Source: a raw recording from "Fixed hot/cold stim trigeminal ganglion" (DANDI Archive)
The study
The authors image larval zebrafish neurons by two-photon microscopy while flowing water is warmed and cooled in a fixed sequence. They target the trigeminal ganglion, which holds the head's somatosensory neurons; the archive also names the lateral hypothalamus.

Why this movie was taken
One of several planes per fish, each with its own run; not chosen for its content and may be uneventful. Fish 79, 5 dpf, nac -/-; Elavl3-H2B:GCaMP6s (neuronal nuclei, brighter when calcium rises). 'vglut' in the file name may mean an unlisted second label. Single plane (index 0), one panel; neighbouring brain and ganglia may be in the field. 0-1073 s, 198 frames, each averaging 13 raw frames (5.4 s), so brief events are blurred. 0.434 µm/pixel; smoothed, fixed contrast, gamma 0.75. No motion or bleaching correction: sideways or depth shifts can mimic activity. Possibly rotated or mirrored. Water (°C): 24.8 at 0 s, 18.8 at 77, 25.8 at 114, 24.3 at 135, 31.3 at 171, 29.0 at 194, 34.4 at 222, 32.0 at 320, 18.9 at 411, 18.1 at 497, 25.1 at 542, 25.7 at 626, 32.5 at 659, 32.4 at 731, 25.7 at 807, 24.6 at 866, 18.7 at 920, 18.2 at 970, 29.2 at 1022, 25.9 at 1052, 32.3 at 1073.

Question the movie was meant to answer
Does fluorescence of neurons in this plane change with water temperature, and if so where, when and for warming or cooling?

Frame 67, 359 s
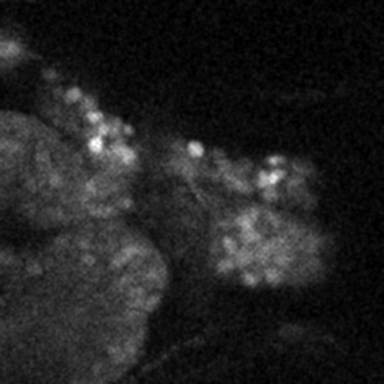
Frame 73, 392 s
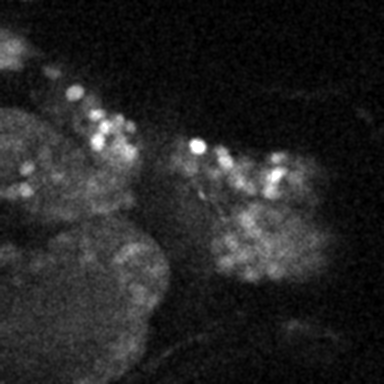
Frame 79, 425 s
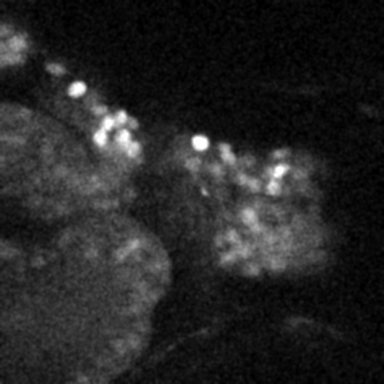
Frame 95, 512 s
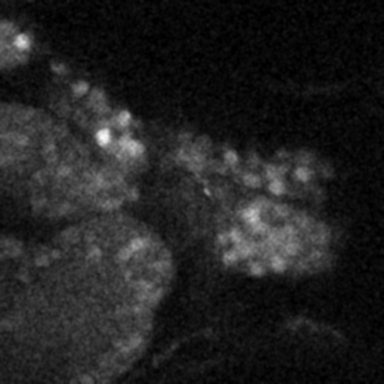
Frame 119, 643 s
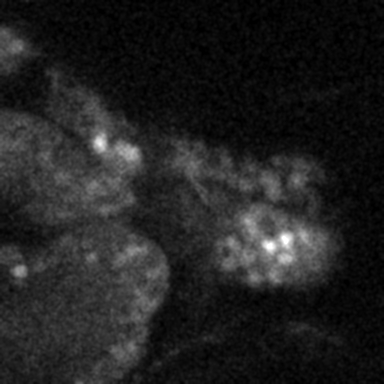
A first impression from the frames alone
Cooling neurons start while the water is still hot and quieten at a steady mild temperature, so they signal cooling relative to the recent past. Seen: an outer-edge nucleus begins at about 310-316 s with water near 32 °C, and per the notes the same nucleus leads again at 746-752 s at the start of cooling from 32.4 °C. The brain-facing chain cell and outer chain cells are clearly up at 795 s, although that ramp ends only at about 25.7 °C, and are mostly down by 855 s near 25 °C. The compact cluster does not follow. Inference: these cells report falling temperature or relief from heat at warm absolute temperatures rather than a fixed cold threshold. The logged 34.4 °C at 222 s and 32.0 °C at 320 s suggest that even slow cooling in heat might recruit the lead cell.

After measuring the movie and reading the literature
Some cooling neurons compare water with recent past
In one zebrafish larva, about half of the head-ganglion nerve cells that brightened on a long cooling were also brighter while water fell from heat to about 26 °C than later when it was slightly colder but nearly steady, which a fixed cold threshold cannot explain; two nuclei began while water was still above 30 °C on both such ramps.

The limits come first: this is one fish. In two others, 1 of 3 and 0 of 6 suitable cells behaved this way, and fish 48 went the opposite way. The clean experiment, equal cooling steps from several starting temperatures, was not performed.

A neuron that reports cold may act as a thermometer or as a comparator with the recent past. The first reader proposed the comparator. What is seen supports that for about half the cooling cells.

Two of 27 cooling cells, one at the brain's outer edge and one in the chain, left baseline above 30 °C on both ramps down from heat (visible). Most began between about 25 and 29 °C. On a ramp starting at 24.6 °C, median onset was 22.2 °C, so onset moves with starting temperature, but not by a constant drop.

The stimulus contains a useful comparison. From 780 to 812 s water fell to 25.6 °C; from 842 to 858 s it was slightly colder but nearly steady. A thermometer, even a delayed one, should be brighter in the second period. Among 20 cells chosen on a different ramp, 11 were significantly dimmer, 2 brighter and 7 unchanged. Three further planes of this fish gave 12 of 21, 10 of 20 and 7 of 20 dimmer, with 2, 0 and 0 brighter; the same neuron may appear in several planes. No compact-cluster nucleus (0 of 15) met the cooling criterion. Drift follows temperature and light spills from neighbours: correcting for either cut the main effect from 0.57 to 0.34 dF/F but did not abolish it, and unselected nuclei stayed near zero.

The mechanism is untested. Predicting held-out ramps, an adapting baseline beat absolute temperature in 74 of 111 cells of this fish and lost in 24; cooling rate did about as well as the adapting baseline. A short warm spell followed by 2 °C of cooling should separate these. It favoured a slow baseline in 6 of 8 and 6 of 6 cells in two planes, but only 2 of 11 and 3 of 9 in the others, so it is unresolved. Some cells stay bright throughout the cold hold, so a tonic signal coexists. A special 'heat relief' cell rests on 1 of 20 cells, with 7 of 20 opposite.

No source paper was found and the record states no result. The nearest paper opened shows mouse corneal trigeminal cold endings responding to drops of about 2 °C from 34 °C; adaptation of cold receptors is also established. What remains is a zebrafish case of a known kind. Cell identity, skin temperature and time constant are unknown.

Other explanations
1. Fixed absolute threshold with lag. For: 24 of 111 cells fit it better than adapting ((199,199): 0.88 against 0.70); 37 of 81 show no significant quieting and 4 the reverse; fish 48 goes this way in 6 of 6 (none fell significantly, median -0.36). Against: 40 of 81. True of a minority here; 15% as the sole account.
2. Pure cooling rate. For: level with or above adapting in planes 1 and 3. Against: little response to the 171-194 s cooling in planes 0 and 1; some cells outlast ramps. 35% for the non-tonic cells.
3. Desensitising cold response. For: (192,147) falls by 455 s with water near 18 °C. Against: onset near 31-32 °C but silence at 25.7 °C (590-622 s). Not cleanly separable from adaptation. 15%.
4. Drift or out-of-focus light. For: drift follows temperature; rings carry 0.33-0.38 of the change in fish 79; corrections cut the main median from 0.57 to 0.34. Against: a positive median survives both corrections in all four planes; unselected nuclei within ±0.1 after drift regression; drift is broadly one-way while cells fall then rise. 10% as the whole cause, though it inflates size.
5. Movement, touch or flow. For: synchronous bursts near 44, 131, 643, 863, 930 s recruit some chain cells. Against: they last 1-3 frames, unlike the ramps. 5%.

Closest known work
Nearest opened: PMC10454529 (opened, passages). Mouse corneal trigeminal cold thermoreceptors increase firing after a drop of only 2.2-2.4 °C from basal 34 °C; low-threshold ones respond above 30.5 °C. Same: trigeminal cooling responses starting in warmth. Differs: mouse nerve endings, one baseline.
- PMC1087877 (opened, passages): cold receptors adapt during prolonged cold, TRPM8 currents adapt with calcium. Same: history dependence. Differs: mammals, adaptation to cold.
- PMC5492152 (opened, passages): mouse fibres with dynamic and static cold components, one dynamic type with threshold near 30 °C.
- PMC10624821 (opened, passages): fly central neurons track rate beside thermometer cells; insect, also respond to heating.
- PMC10423815 (opened, passages): larval zebrafish trigeminal and lateral line mechanical responses; temperature only mentioned as a trigeminal modality.
- PMC7468449 (opened, passages): TRPM8 activation at 25-18 °C; its references name Brenner 2014 'A dynamic set point for thermal adaptation requires PLC-mediated regulation of TRPM8 in vivo' (PMC4197096, not openable; title only).
- PMC8320254 (opened, no matching passage). PMC10301734 (opened, passages): TRPM8 threshold is an operational measure. PMC5985529 not openable.
Left as new: the pattern in larval zebrafish ganglia, one fish.

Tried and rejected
Measurements against the reading:
- Other fish: 1 of 3 and 0 of 6 quieted; fish 48 goes the opposite way, although its fits favour adapting over absolute in 7 of 8 cells, so fit and contrast disagree there.
- Main movie: 2 of 20 rose and 7 of 20 did not change significantly; 4 of 81 rose and 37 of 81 not significant in fish 79.
- Ring subtraction and drift regression reduce the main effect to 0.34; in plane 2 ring subtraction reduces 0.64 to 0.19.
- Dip test: not upheld in planes 2 and 3 (2 of 11, 3 of 9); plane 2 median dip response +0.78. The eight-cell version in a check was selected on the tested ramps, so a check replaces it.
- Heat relief: 1 of 20, opposite in 7 of 20.
- Absolute beats adapting in 24 of 111, rate beats adapting in 37 of 111; fitted time constants scatter from 15 to 480 s.
- Constant temperature drop at onset: not supported (medians 25.4, 28.7, 22.2 °C).
- Slow cooling in heat (222-320 s): (93,117) only +0.23, (127,129) +0.75; main median 0.11.
- (52,77), (117,123), (199,199) stay bright at 18-19 °C, a tonic signal.
- Some rate fits gave hugely negative held-out R2 from near-empty features; medians used. First script crashed.

Processing: one optical plane, no projection. Averaging to 5.4 s blurs onsets but cannot make a fall lasting tens of seconds. Fixed contrast clips up to 0.4% of pixels and may flatten the brightest peaks, not the 780-858 s contrast. The whole run was used, not an excerpt. Uncorrected depth motion could contribute.

